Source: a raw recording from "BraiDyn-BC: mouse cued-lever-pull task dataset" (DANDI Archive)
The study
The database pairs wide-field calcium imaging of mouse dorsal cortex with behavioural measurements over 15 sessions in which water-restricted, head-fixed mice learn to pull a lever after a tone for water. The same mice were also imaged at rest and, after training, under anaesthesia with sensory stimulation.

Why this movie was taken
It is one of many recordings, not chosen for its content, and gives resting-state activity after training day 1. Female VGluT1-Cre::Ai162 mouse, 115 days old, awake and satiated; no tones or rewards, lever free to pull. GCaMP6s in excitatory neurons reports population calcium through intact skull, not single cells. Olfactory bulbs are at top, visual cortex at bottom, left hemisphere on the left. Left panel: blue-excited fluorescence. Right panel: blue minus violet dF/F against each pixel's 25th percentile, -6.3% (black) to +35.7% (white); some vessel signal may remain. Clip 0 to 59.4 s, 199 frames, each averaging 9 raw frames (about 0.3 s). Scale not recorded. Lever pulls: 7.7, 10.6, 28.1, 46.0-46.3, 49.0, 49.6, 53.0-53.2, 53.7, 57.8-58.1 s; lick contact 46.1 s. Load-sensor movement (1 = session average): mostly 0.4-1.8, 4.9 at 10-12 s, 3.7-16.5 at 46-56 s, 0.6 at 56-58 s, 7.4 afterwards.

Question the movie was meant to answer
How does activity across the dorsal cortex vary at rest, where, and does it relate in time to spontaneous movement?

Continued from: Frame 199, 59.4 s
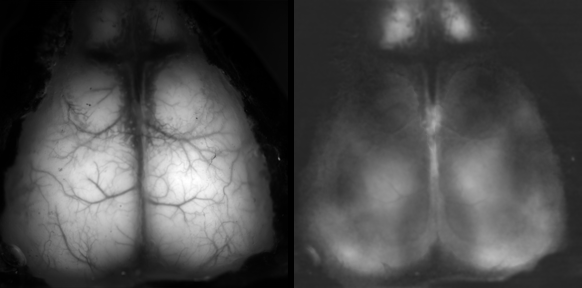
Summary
VGluT1-expressing excitatory neurons carry GCaMP6s, so each cortical patch reports the summed calcium of many cells, with some residual blood signal. At rest the dorsal cortex moved through recurring, mostly bilateral regional states, probably shaped by thalamic, callosal and corticocortical connections plus arousal.

A right-dominant visual event was fading as the clip began. A limb/trunk surge came with the 7.7 s pull, and a frontal-to-somatosensory sequence bracketed the 10.6 s pull, after which frontal cortex shut down first. With little recorded movement, frontal-lateral states arose at 15.6-17.1, 21.0 and 35.1 s, twice spreading backward. The paired presumed limb/trunk areas dipped at 19.5 s, near-sheet-wide states appeared around 22.5 and 27.6 s, and frontal and lateral cortex together hit the clip's deepest low at 29.7 s. Right visual cortex jumped alone at 38.1 s.

Surges from 45.6 s accompanied the main movement bout. After a brief shutdown near 48 s, limb/trunk and visual cortex stayed active to about 55 s, while barrel and frontal cortex followed different courses. Activity collapsed by 56.4 s, then surged again around the 57.8 s pull.

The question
Partly answered. Resting activity varies regionally: visual, frontal-lateral and limb/trunk territories rise and fall in different combinations, usually on both sides (19.5, 41.1 and 49.5 s). Over the 2 s load-sensor readings, limb/trunk signal followed log movement closely (correlation about 0.9), barrel and frontal signal much less (about 0.4-0.5), and visual signal in between. Some rises began before pulls (10.6, 28.1, 46.0 and, briefly, 49.0 s), so pull feedback cannot start them; earlier body movement, arousal or preparation could, and limb cortex also carries early information before self-initiated pulls in other mice [PMC9671502]. The 7.7 and 57.8 s surges came too close to their pulls to show a lead. Movement is not required, since large states occurred at 15.6-24 and 33.6-38.4 s with load readings at or below average, although whisking and eye movements were not given. Frontal activity did not track continuing movement. Several frontal undershoots, especially near 12 and 56 s, are weak or absent in the uncorrected fluorescence and should not be read as silenced neurons; the 29.7 s low is present in both. With few pulls, 2 s movement readings, slow GCaMP6s and residual vascular signal, neither cause nor exact lag can be settled.

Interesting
First, the presumed limb/trunk and barrel areas can move oppositely: limb/trunk fell at 19.5 s and dominated at 49.5-54.3 s beside low barrel pockets. Body and face maps may receive separate drive or inhibit each other, but opposition is occasional, since the two rise and fall together through most of the quiet period (correlation about 0.7). The barrel identity is supported by whisker-pad stimulation of this mouse under anaesthesia; the limb/trunk identity rests on position. Paw stimulation with whisker and paw video would test it.

Second, right visual cortex dominated at 0.0, 38.1 and 56.7 s, with the left often joining later or weakly, while the left dominated at 39.9-40.5 s. The 38.1 s jump is as large without blood correction, so it is a real calcium event, in the territory a left-eye flash drives. Left-eye input or local drive could explain it. Recordings in darkness with both eyes tracked would discriminate.

Third, the olfactory bulbs follow body movement more closely than any cortical area sampled (correlation 0.91 with log load), yet in quiet periods they tend to fall as frontal and barrel cortex rise (about -0.4 to -0.55, with no relation to visual cortex). Sniffing is a plausible link, since bulb output cells are modulated by sniffing even without odour [PMC3610170], and sniffing may quicken with movement or arousal. I am only moderately confident, because blood signal may contribute. Simultaneous respiration recording and calcium-insensitive fluorescence controls would test it.

